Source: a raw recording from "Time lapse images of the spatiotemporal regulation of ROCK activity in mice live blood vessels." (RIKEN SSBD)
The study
Subcutaneous arterioles of living mice were imaged by two-photon microscopy before and after focal laser ablation. Across the collection, mice carried FRET biosensors for ROCK, ERK or PKA, or a smooth-muscle calcium sensor; some received fasudil, hexamethonium, atropine or PBS. The ablations were made to study vessel responses to local injury.

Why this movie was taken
It is one of several hexamethonium recordings (ganglionic nicotinic receptor blocker, presumably given beforehand; dose unknown), alongside control and atropine recordings. Grey is the sum of two near-identical emission channels, probably a widely expressed FRET biosensor (label not recorded); it shows structure, not enzyme activity. One optical plane, 186 x 74 µm, 0.290 µm/pixel; 111 frames, 1.26 s apart, 0 to 139 s. Frames 1-25 are baseline; 26-36 are black, with no images. The ablation is inferred to fall in this pause, at an unrecorded moment; imaging resumes at frame 37 (45 s). The saved target, presumably the ablation site, is 46% across and 62% down. Frames are means of two raw frames, smoothed, with no motion or focus correction, so position or focus may shift. Oblique streaks in the lumen are probably moving blood cells.

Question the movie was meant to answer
With hexamethonium given, does the arteriole's shape or calibre change after focal ablation and, if so, where and for how long?

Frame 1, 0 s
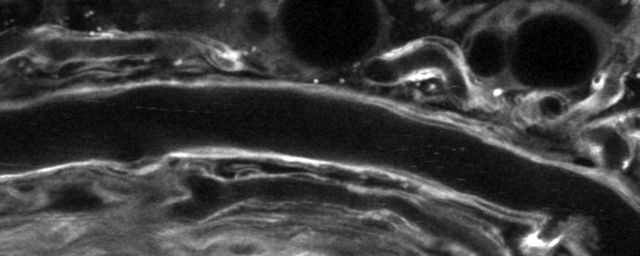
A subcutaneous arteriole crosses the field, a resistance vessel that sets local blood flow by changing its calibre. Its thin wall should contain an endothelial lining, wrapped in smooth muscle and then connective tissue, although this structural signal does not assign each layer to a cell type. Smooth muscle normally holds partial tone: calcium activates myosin light-chain kinase, while ROCK restrains myosin phosphatase, and sympathetic nerves, endothelial signals and pressure adjust the balance.

Hexamethonium should interrupt transmission through autonomic ganglia, lowering centrally driven sympathetic tone. It should spare the muscle's own contractile machinery, local mediators and, largely, transmitter release from injured nerve endings. The coming ablation, apparently aimed at the wall on the vessel's inner curve near mid-length, therefore tests whether injury can still constrict the vessel without a ganglionic relay.

At baseline the arteriole is open, with a lumen roughly 15–21 µm wide in this plane and no focal constriction. It is not intact, however: far from the target, the inner-curve wall is interrupted by an intensely bright cup, and a small granular mass beside it projects into the lumen, probably an early thrombus at an older injury. On the other side of the target, the same wall makes a slight step; flow direction is unknown. Fine streaks in the lumen suggest that blood is moving. Large dark, round profiles outside are probably adipocytes, beside smaller vessels and fibrous tissue. One frame cannot show how much tone remains.

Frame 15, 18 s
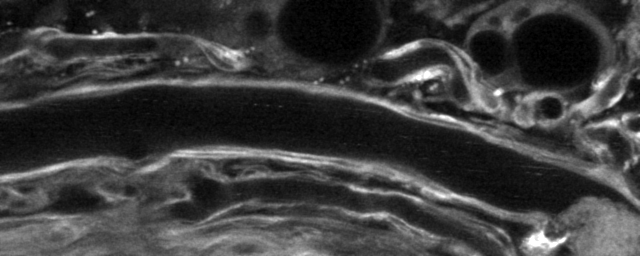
The arteriole is probably forming a platelet-rich thrombus before the presumed ablation. A granular mass beside the intensely bright break in the inner-curve wall, well away from the saved target, grows steadily from a faint cap to a dense, lobed body more than 25 µm long. By 18 s only a narrow channel separates it from the opposite wall in this plane. Neighbouring tissue shifts back and forth in focus, but the mass enlarges throughout, which favours real accumulation over drift.

Exposed collagen and von Willebrand factor typically capture platelets, whose released ADP and thromboxane recruit more. If platelets carry the biosensor, that would explain the signal. The bright break may be an earlier laser lesion.

Because growth was already under way at the first frame, the vessel had probably been injured before recording began. Elsewhere its calibre holds, with no sign of constriction, though platelet thromboxane and serotonin, or altered flow, could now confound later changes.

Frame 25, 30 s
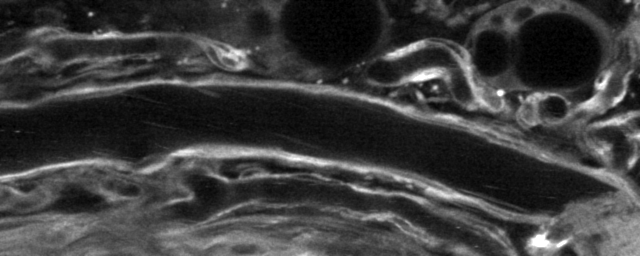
The thrombus now probably spans the arteriole in this plane. Its exposed surface recedes and re-forms around 20–24 s, with tissue also shifting in focus, then looser, lobed aggregates fill the remaining gap. By 28–30 s the mass meets the opposite wall, and the dark pockets within it partly close. This would fit newly captured platelets packing together, through fibrinogen bridges between their activated integrins, while flow shears and rearranges the looser outer layer.

Blood still moves in the open segment, where streaks persist, so the plug is probably leaky, open above or below the plane, or bypassed by a branch. Longer, steeper streaks than at 18 s could mean slower flow, but the heartbeat could also vary them.

The vessel around the future target keeps its roughly 17 µm calibre. Smooth muscle therefore shows no spreading constriction despite a growing thrombus nearby, but the coming ablation will test an arteriole whose flow is probably already compromised.

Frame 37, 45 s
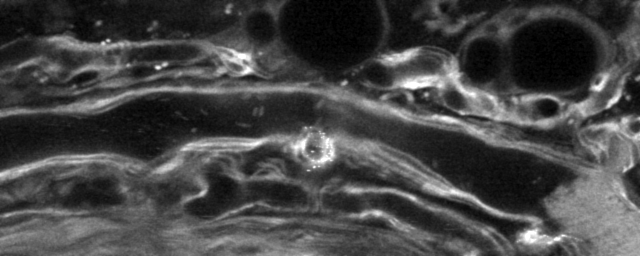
The arteriole is already constricting along nearly all the length in view, most strongly around a fresh laser injury. A roughly 11 µm lesion now sits in the inner-curve wall at the saved target, its bright punctate rim probably heat-damaged, autofluorescent material rather than biosensor. The lumen beside it has fallen from about 18 to 9–10 µm, and just toward the thrombus hazy walls leave only 5–7 µm. On the other side the narrowing reaches at least 85 µm: the segment beyond the wall step has shrunk from about 18 to 11–14 µm. Only the step itself and the stretch beside the thrombus, more than 40 µm from the lesion, stay wide. The onset was hidden by the pause.

Damaged smooth muscle probably admits calcium and releases ATP, while depolarisation spreads through gap junctions and ROCK sustains contraction. With ganglia presumably blocked, local signals appear sufficient. However, surrounding tissue has changed plane, so an off-centre cut may exaggerate the narrowing; lower pressure could add passive recoil.

The earlier thrombus is now denser and more uniform, filling the lumen in this plane, and similar signal fills a small vessel just outside the opposite wall that was dark at baseline. Blood cells appear as short, sometimes doubled marks instead of long streaks, suggesting flow has slowed sharply, through the plug, constriction or both.

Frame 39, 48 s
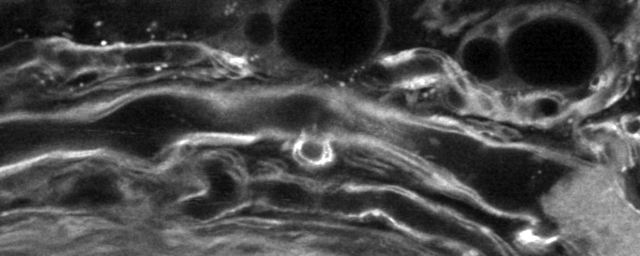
The arteriole's constriction is deepening along its whole open length, most sharply in the segments flanking the laser lesion. About 25 µm from it, on the side away from the thrombus, the wall swells inward as a broad, blurred bulge on the outer curve, and the lumen roughly halves within 3 s. Farther that way, 60–85 µm from the lesion, the channel also narrows, from 11–14 to 8–10 µm. Toward the thrombus, wall-like signal spreads across the lumen, but beside the lesion a pocket about 9 µm wide remains. Smooth muscle killed at the target probably cannot shorten, while intact neighbours contract on calcium entry and local signals. The blur fits front and back walls closing into the plane, though bending out of focus could mimic it.

The lesion has settled from a speckled ring into a smooth cup open toward the lumen, perhaps because microbubbles dispersed; no leak is visible.

The thrombus is little changed, and the lumen beside it stays wide. Fine, lengthwise streaks in the opposite, open segment suggest blood still moves there, so flow has not stopped everywhere.

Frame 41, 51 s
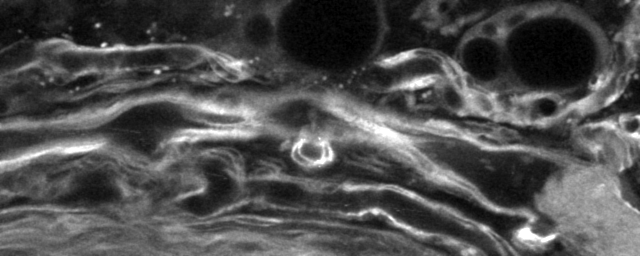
The arteriole has nearly shut on both sides of the laser lesion. On the side away from the thrombus, the outer wall folds inward until only a slit about 1 µm wide remains. A thin line bounds a dark lens about 11 µm long within the fold, perhaps lining buckled by the shortening muscle around a trapped sliver of lumen, or a nucleus lacking sensor. Toward the thrombus, the walls merge into an oblique band across the lumen in this plane. Because adipocytes and fibrous tissue hardly move, contraction now explains this better than focus drift. A pocket about 7–8 µm deep remains beside the lesion, consistent with disabled muscle there.

The open segment 60–85 µm away keeps pace: its lumen roughly halves within 3 s to 4–6 µm, and the wall thickens. Conducted depolarisation is likely; in isolated mouse renal arterioles a constriction evoked at one end travels along the wall, over a shorter distance when connexins 40 or 45 are missing [PMC7431600]. Falling pressure could help here.

Specks appear briefly at the lesion's mouth, perhaps debris or early platelets. The thrombus edge advances about 2 µm toward the lesion, by growth or by displacement as the vessel contracts.

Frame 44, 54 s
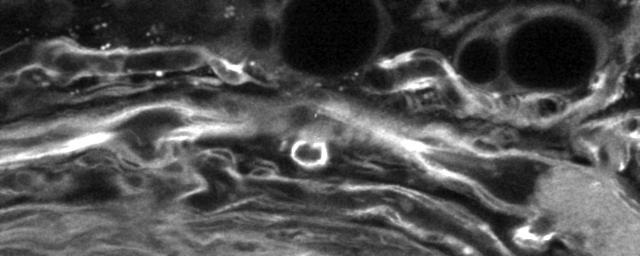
The arteriole's constriction nears its greatest extent. On the side away from the thrombus, the walls meet 50–65 µm from the lesion by 52–54 s, pinching the vessel just beyond the wall step, while farther out, at 70–85 µm, a hazy channel 3–4 µm wide remains. Muscle this far from the laser was probably recruited by conducted depolarisation or released mediators, with calcium and ROCK-supported myosin activity driving shortening despite presumed ganglionic block. The narrowing has been smooth since imaging resumed while adipocytes keep their plane, so movement out of the section is unlikely to explain most of it.

One pocket about 12 µm deep persists where the inner wall is interrupted, probably the mouth of a side branch. Streaks there become scarce, consistent with little flow.

Toward the thrombus, constriction also reaches farther: the lumen 43 µm from the lesion falls from about 10 to 6 µm, and only the last stretch beside the plug stays wide. The thrombus itself changes little.

Beside the lesion the pocket shrinks to roughly 7 by 4 µm, so damaged muscle does not hold the lumen open; intact muscle opposite or alongside probably closes it. The lesion's mouth has also closed, turning the cup into a ring.

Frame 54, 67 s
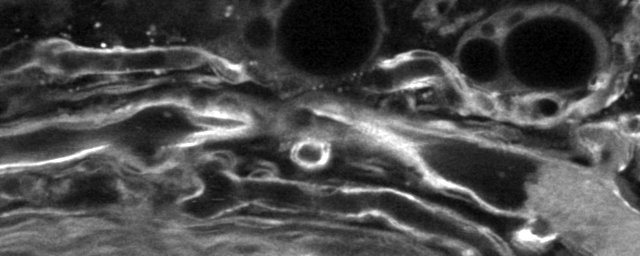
The arteriole's constriction is probably retreating to a core around the lesion. The far segment relaxes from its outer end inward: 70–85 µm from the lesion the channel grows from about 4 to 7–9 µm between 55 and 67 s, whereas the pinch near 60 µm holds until about 64 s, then opens to 4–5 µm and rejoins the side-branch pocket. Toward the thrombus, the lumen 43 µm away is narrowest and haziest at 55–58 s, at about 5 µm, then clears and widens to roughly 12 µm by 67 s. Between these segments, about 50 µm of vessel remains shut in this plane, apart from the small pocket beside the lesion.

Distant muscle probably relaxes as conducted depolarisation fades and calcium is cleared, letting residual pressure reopen the lumen. Nearer the wound, continuing calcium entry, mediators and perhaps ROCK could sustain contraction despite presumed ganglionic block. The whole field is jolted at 59–60 s, but the widening continues after it settles, which favours relaxation over refocusing.

The thrombus persists, its edge 1–2 µm nearer the lesion. Sparse streaks mean the wider lumen need not indicate restored flow.

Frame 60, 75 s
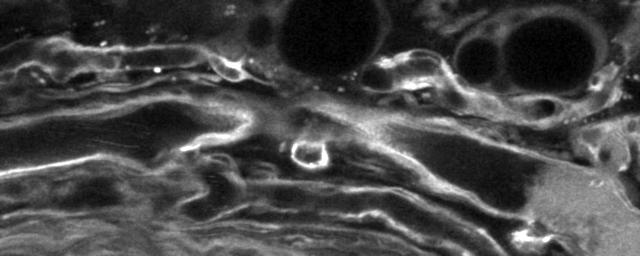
The arteriole keeps relaxing from its outer reaches inward, leaving a shorter closed core around the lesion. On the side away from the thrombus, the outer channel widens progressively from 7–9 to 11–12 µm, the former pinch near 60 µm recovers from about 5 to 11 µm, and the folded tissue beside the core gives way to a blunt lumen end by 75 s. Toward the thrombus, the lumen recovers some 5–10 µm of length as the oblique band thins, so the core shortens from roughly 50 to 40–45 µm. Distant muscle is probably clearing calcium and regaining myosin phosphatase activity, letting pressure stretch it, while muscle near the wound still receives local stimuli. Neighbouring tissue holds its plane through this change, which supports a real reopening.

Streaks are clearer in the reopened far segment, suggesting that blood moves there again although the core still looks shut; the probable side branch could carry it. The thrombus edge holds its position, so the gain on that side comes from the wall, not clot retraction.

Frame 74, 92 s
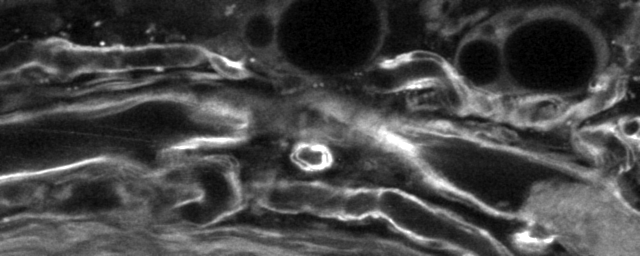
The arteriole's recovery has become lopsided: the far segment keeps widening, to 13–14 µm, but on the thrombus side the core closes again. There, the walls merge into a denser oblique band and the lumen tip retreats some 8 µm toward the thrombus, lengthening the closed core to about 50 µm. The lumen 34 µm from the lesion falls from roughly 10 to under 2 µm, mostly between 81 and 91 s, while adipocytes hold their plane, so renewed contraction is more likely than refocusing. Muscle near the wound probably still receives calcium-mobilising mediators, perhaps with ROCK support, despite presumed ganglionic block; platelet thromboxane or serotonin could add to it.

Meanwhile the thrombus lets go of the opposite wall. Within about 3 s, at 76–79 s, its outer face recedes and a channel 3–5 µm wide opens beside it, while the small vessel outside that wall loses most of its thrombus-like signal by about 81 s. Loose outer platelets were probably shed as pressure returned, though refocusing of this region could contribute. Long streaks at 79–87 s show blood moving again between core and plug. The channel's far end dims again by about 91 s, so the passage may be partly refilling.

Beside the lesion, the small pocket becomes faint and intermittent from about 81 s. Streaks persist in the far segment.

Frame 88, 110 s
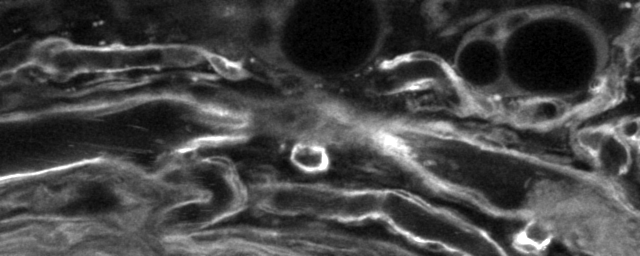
The arteriole has settled into a sustained constriction, holding a closed core of about 50 µm around the lesion while the far segment stays open. The thrombus-side lumen does not regain the length lost by 92 s, supporting real renewed closure. Muscle near the wound probably keeps myosin phosphorylated, perhaps through continuing calcium entry and ROCK, without needing ganglionic drive.

Between core and plug, small rounded bodies about 2–3 µm across, seen only singly before, become numerous from about 100–102 s and change position between frames. Their size fits platelets or small aggregates, either shed from the thrombus or already suspended; their compact outlines, in place of the long streaks of 79–87 s, suggest that flow in this pocket has slowed. The thrombus keeps its extent and still stands off the opposite wall, although the channel between them is hazy at its far end. Beyond the core, short streaks indicate blood still moving, probably through the side branch.

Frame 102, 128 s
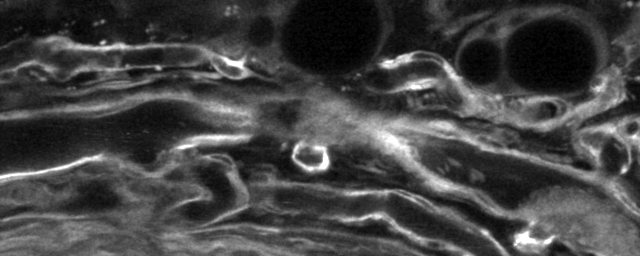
The arteriole is sustaining its constriction into the second minute after injury, but the core is probably starting to relax on the side away from the thrombus. Between the blunt lumen end and the lesion, the merged wall has been darkening gradually since about 107 s, and by 117 s a hazy dark patch about 10 µm long is present and remains. Small bodies appear inside it at times, as in open lumen, which favours a reopening space over a gap in the wall. The thrombus-side band stays closed, so the muscle or its local stimuli may differ between sides; presumed ganglionic block has not prevented a prolonged response.

In the pocket between core and plug, the small bodies gather near the core at 116 s, appear closer to the plug by 119 s, then scatter; by 128 s some lie back toward the core. Their smeared or repeated outlines suggest slow swirling rather than steady through-flow, perhaps driven by pulsation. The thrombus shows a rounder face, and its gap along the opposite wall widens slightly to about 4–6 µm, consistent with a leaky plug, compaction or a shifted section. Small streaks persist in the open far segment.

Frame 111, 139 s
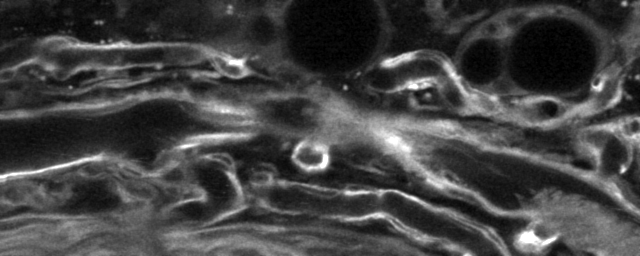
The arteriole is still constricted when the recording ends, about 94 s after the first post-ablation image, so this movie gives only a minimum duration. The hazy patch between the open far segment and the lesion has deepened further and reaches roughly 12–15 µm, which strengthens the case for slow, partial relaxation there. No clear channel yet crosses the core, and a slight plane change in deeper tissue around 133 s makes the size of the gain uncertain.

On the thrombus side, the walls stay merged; muscle there probably keeps its myosin phosphorylated through local calcium signals and perhaps ROCK. The small bodies become sparse in this plane, having moved away, settled or left the section. The thrombus persists with a more scalloped face and now stands about 5–6 µm off the opposite wall, by compaction, shedding or a shifted section.

Overall, the response was strongest and longest around the wound, while its distant component was brief. Presumed ganglionic block did not prevent it, but with no control in this recording, and with an existing thrombus, hexamethonium's effect on its size or duration cannot be judged.

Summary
The arteriole sets local flow through smooth-muscle tone, governed by calcium-driven myosin activation and ROCK restraint of myosin phosphatase. Its lumen, about 17 µm wide near the target, kept its calibre through baseline (0–30 s), while a probable platelet thrombus, already present at the first frame beside a separate wall break, grew to span the lumen in this plane by about 28–30 s.

At 45 s the inner-curve wall carried a fresh lesion. The lumen beside it had narrowed to 9–10 µm, and the segment 60–85 µm away had already narrowed from about 18 to 11–14 µm. Both flanks nearly shut by 51 s. Walls then met 50–65 µm away by 52–54 s, while a 3–4 µm hazy channel remained farther out. The far segment relaxed from its outer end inward between about 55 and 75 s, leaving a closed core of 40–50 µm. The thrombus-side edge relaxed until about 77 s, then closed again by 92 s. At 76–79 s the thrombus pulled away from the opposite wall and blood briefly streaked past it. The core persisted to 139 s, with a patch on the other side slowly darkening from about 107 s, probably reopening.

Muscle near the wound probably received lasting local stimuli, while distant muscle responded briefly to conducted depolarisation or mediators. The movie does not show these signals.

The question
Partly answered. With hexamethonium presumably given, the arteriole constricted strongly after the inferred ablation. The frames at 0 and 45 s show the change from open to narrowed over at least 85 µm; 51–54 s show near-closure on both sides of the lesion and the distant pinch; 55–75 s show outer recovery; 92–139 s show the sustained core. Distant pinching lasted roughly 12 s before reopening began, whereas the core was still closed at 139 s, at least 94 s after imaging resumed. Onset is hidden by the pause, full duration is unknown, and plane shifts make widths approximate. Ganglionic transmission seems unnecessary, if the block was effective. Hexamethonium's effect on duration cannot be judged from this vessel: of two control recordings in the collection, one reopened largely within about 25 s of imaging resuming, whereas the other stayed tight near its lesion for roughly a minute, and neither had a thrombus at baseline.

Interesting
First, the thrombus formed before the inferred ablation, so the vessel was probably already injured. Its thromboxane or serotonin, or lost pressure, could bias the response. I am fairly confident it is a thrombus, less so of its influence. Labelled platelets, plasma dye and antiplatelet treatment would test both.

Second, the vessel showed two timescales: brief distant narrowing and a lasting core. In mouse renal arterioles, constriction is conducted along the wall, over a shorter distance without connexin 40 or 45 [PMC7431600]; here this could separate conducted depolarisation from local calcium and ROCK signalling. Confidence in the two timescales is fairly high, because the changes were smooth while surrounding adipocytes mostly held their plane; the cause is a guess. Rapid volumetric imaging with calcium and ROCK sensors, gap-junction block and fasudil could test it.

Third, recovery was lopsided: the thrombus side closed again at 81–92 s while the far side stayed open. This followed within seconds of the thrombus loosening and blood moving past it, so renewed delivery of platelet products is one candidate; as flow then slowed, with small bodies drifting in numbers from about 100 s, trapped vasoconstrictors or low pressure are others. The probable side branch may supply the other side. The asymmetry is fairly secure, its cause speculative. Repeating ablations in thrombus-free vessels, with flow measured, would help.

